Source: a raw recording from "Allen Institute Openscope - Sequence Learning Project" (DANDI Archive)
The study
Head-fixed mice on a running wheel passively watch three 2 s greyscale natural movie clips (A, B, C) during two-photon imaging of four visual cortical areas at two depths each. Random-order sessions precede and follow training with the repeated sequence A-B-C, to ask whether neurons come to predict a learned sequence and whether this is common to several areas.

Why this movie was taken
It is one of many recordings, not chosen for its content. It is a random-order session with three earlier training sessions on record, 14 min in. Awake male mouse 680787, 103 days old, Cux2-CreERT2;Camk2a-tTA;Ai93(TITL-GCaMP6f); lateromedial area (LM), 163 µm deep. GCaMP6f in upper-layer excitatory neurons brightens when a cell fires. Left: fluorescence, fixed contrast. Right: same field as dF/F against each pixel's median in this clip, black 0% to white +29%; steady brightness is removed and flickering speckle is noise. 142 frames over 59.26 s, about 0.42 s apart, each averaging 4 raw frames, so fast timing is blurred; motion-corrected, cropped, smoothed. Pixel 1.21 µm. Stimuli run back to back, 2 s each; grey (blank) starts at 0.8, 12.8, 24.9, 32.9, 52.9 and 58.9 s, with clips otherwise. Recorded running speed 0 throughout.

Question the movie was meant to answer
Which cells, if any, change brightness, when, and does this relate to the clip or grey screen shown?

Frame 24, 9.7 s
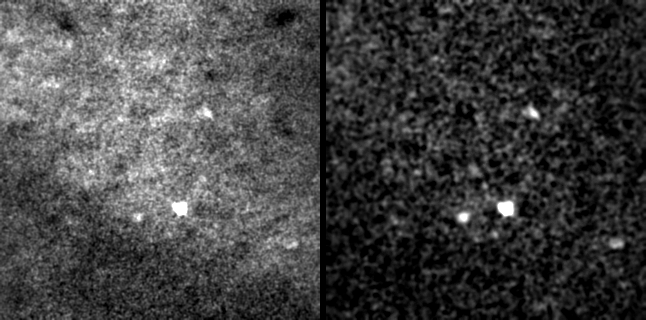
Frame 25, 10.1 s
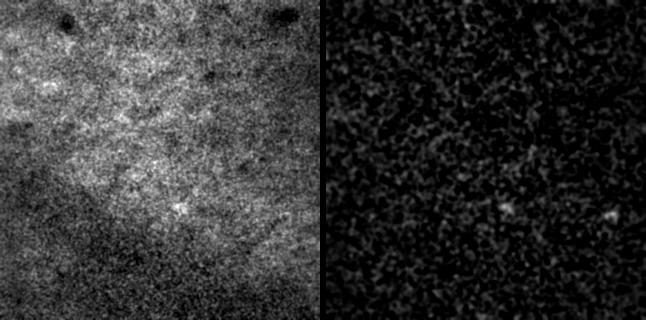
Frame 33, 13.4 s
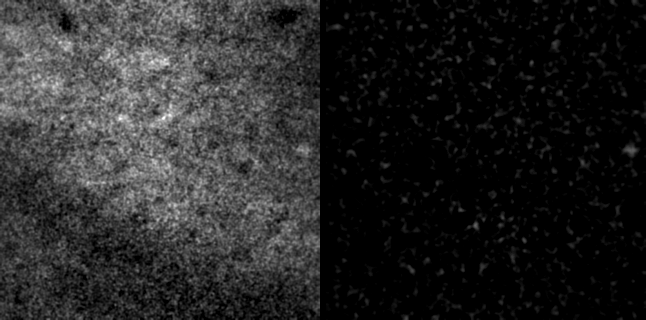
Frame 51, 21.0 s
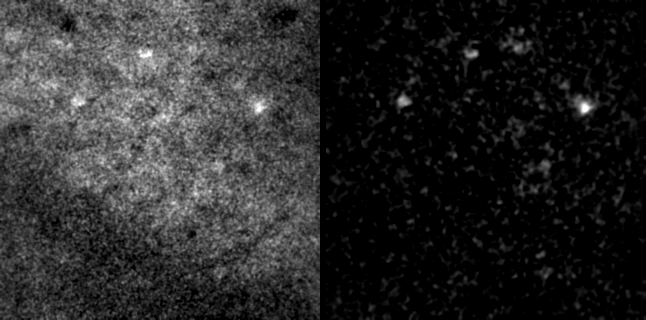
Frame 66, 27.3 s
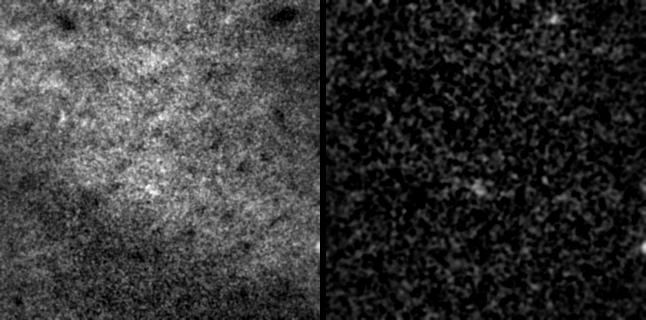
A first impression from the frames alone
An early-C neuron may depend on what came before C: present after grey or B, faint or missing after A. Seen: the same edge-cut soma lights early in the C clips that began at about 26.9 and 34.9 s (after grey) and 50.9 s (after B). It is not visible at 57.2 or 57.6 s, at the matching moment of a C that followed A. The notes record no clear early responder in the C from 6.8 s and only a faint edge cell at 11.3 s, possibly this one; both of those clips also followed A. That gives roughly 3 of 3 against 0-1 of 3, for identical pixels on the screen. Inference: late-A content could leave adaptation or surround suppression, grey could release the cell, or learned order could matter (B-C was trained, A-C was not). The strongest responses followed grey, which favours simple adaptation. The notes stress independence from the preceding clip for other cells, so this would be an exception.

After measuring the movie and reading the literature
Clip-C cell misses trials, cause not shown
In one minute of recording a brain cell tuned to the start of film clip C was weak in all 3 C clips that followed clip A and stronger in the 3 that did not, but what appears to be the same cell responded after A in 2 of 2 cases on a later day and nearly missed 4 of 10 C clips when the order was fixed, so dependence on the previous clip is not established.

The deciding test, the whole-session uncropped trace sorted by preceding clip with pupil and gaze, cannot be run from these files. What can be tested goes mostly, not wholly, against the reader's idea.

The observation is real. A soma cut by the right edge of the LM field brightens about 0.4 s into clip C. It is weak in 3 of 3 C clips after A (z 2.0-3.7) and larger in 3 of 3 others (5.7-15.5), one of them intermediate. The weak trials are not empty; the 11.3 s flash is visible. Motion, a cell displaced from the crop, ROI size, frame averaging and focus do not explain it. The short excerpt could: six clips, grouped after looking, give p 0.05 at best.

The same field was recorded three days earlier and seven days later. Registration leads to an edge cell with the same early-C tuning in both; identity is inferred, and less secure in the later movie. In training all C clips follow B, yet 4 of 10 are weak. So one fixed context gives both hits and misses. In the later random session the cell responds in 2 of 2 clips after A, although one of these (z 7.6) is its weakest hit, and its only miss in 7 follows B. Mean strength is 0.70 after A and 0.73 otherwise.

Three results pull the other way. Pooling the random-order clips gives 3 of 5 weak after A against 1 of 8 otherwise, p 0.08-0.12. At the training failure rate, three or more weak clips of six is common (0.46), but at the 1 in 8 non-A rate it is not (0.029). And 4 of 9 early-C cells in the main movie order their trials the same way, none the reverse; two of those rest largely on one trial. That points to something shared across cells in this minute. It may be state, gaze or suppression by late A; six trials cannot separate them.

I therefore put variable gain, private or shared, at about 60%, and adaptation or suppression by A, perhaps on that day alone, at about 22%. Learned order is unlikely, because the trained order itself often fails. The cause is untested, and nothing here extends beyond one cell in one mouse.

Precisely timed movie responses with variable gain are described in mouse V1 (PMC8397750); this adds only an LM example. No source paper was found.

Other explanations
1. Adaptation or suppression by late A, possibly only on day 103 (about 22%). For: 3 v 3 here; 4 of 9 early-C cells in the same order; pooled 3/5 v 1/8 weak; 4 of 4 after-grey trials respond. Against: 2 of 2 after-A responses in 14811; failures after B (4 of 10 in training, 1 of 2 in 14811). 2. Shared arousal, gain or gaze fluctuation: a sub-case of the best explanation, about half of its 60%. For: second cell (y 19, x 226) co-varies; other active cells track the response (rho 0.88, n=6). Against: rho only 0.23 and 0.46 in the other movies; field brightness before or during C does not predict the response in any of 3 movies. 3. Learned B-C order (about 3%). Against: 4 weak of 10 within the trained order; strong responses after grey and C. 4. Repeat interval since last C (about 5%). For: weak at 4 and 6 s, stronger at 8-16 s. Against: 6.8 s clip weak at 10 s or more; C straight after C is 14.7 in 14811; training gives hits and misses at 6 s. 5. Motion, focus, sampling or crop artefact (about 2%): checks. The remaining 8% is unassigned, mainly wrong cell identity plus causes not listed.

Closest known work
Nearest opened: PMC8397750 (passages): mouse V1 L2/3 natural-movie responses are sparse, precisely timed but stochastic episodes with unstable gain. Same: fixed early-C timing, variable amplitude. Differs: V1, GCaMP6s, no preceding-clip test. What is left as new: only an example in LM. PMC8397766 (opened, passages): drift of movie responses in V1, and notes substantial single-neuron trial variability; no preceding-clip result in the passages read. PMC10849505 (opened, passages): multi-day sequence training in V1 L2/3, with analysis of stimulus and context selectivity and an omission response; closest to the learned-order reading, brief images. Abstracts only: PMC10724159 and PMC3789212, adaptation in mouse V1; PMC2860500, response to an image depends on the preceding image in areas 17/18. I found no paper testing A-to-C natural clips in LM.

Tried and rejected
Lateral motion (at most 0.40 px in all 3 movies), displaced cell in a wide box, ROI size, sampling phase; focus: none explains the misses. Bleaching or drift: mean rises slightly and weak trials fall early and late. Field brightness as predictor: none. Second early-C cell in other movies: no early-C response at the registered positions, so it neither supports nor refutes. A constant 40% failure rate as a general null: not safe, since the 14811 rate is 1 of 7. The three movies from other mice cannot contain this cell and were not opened.

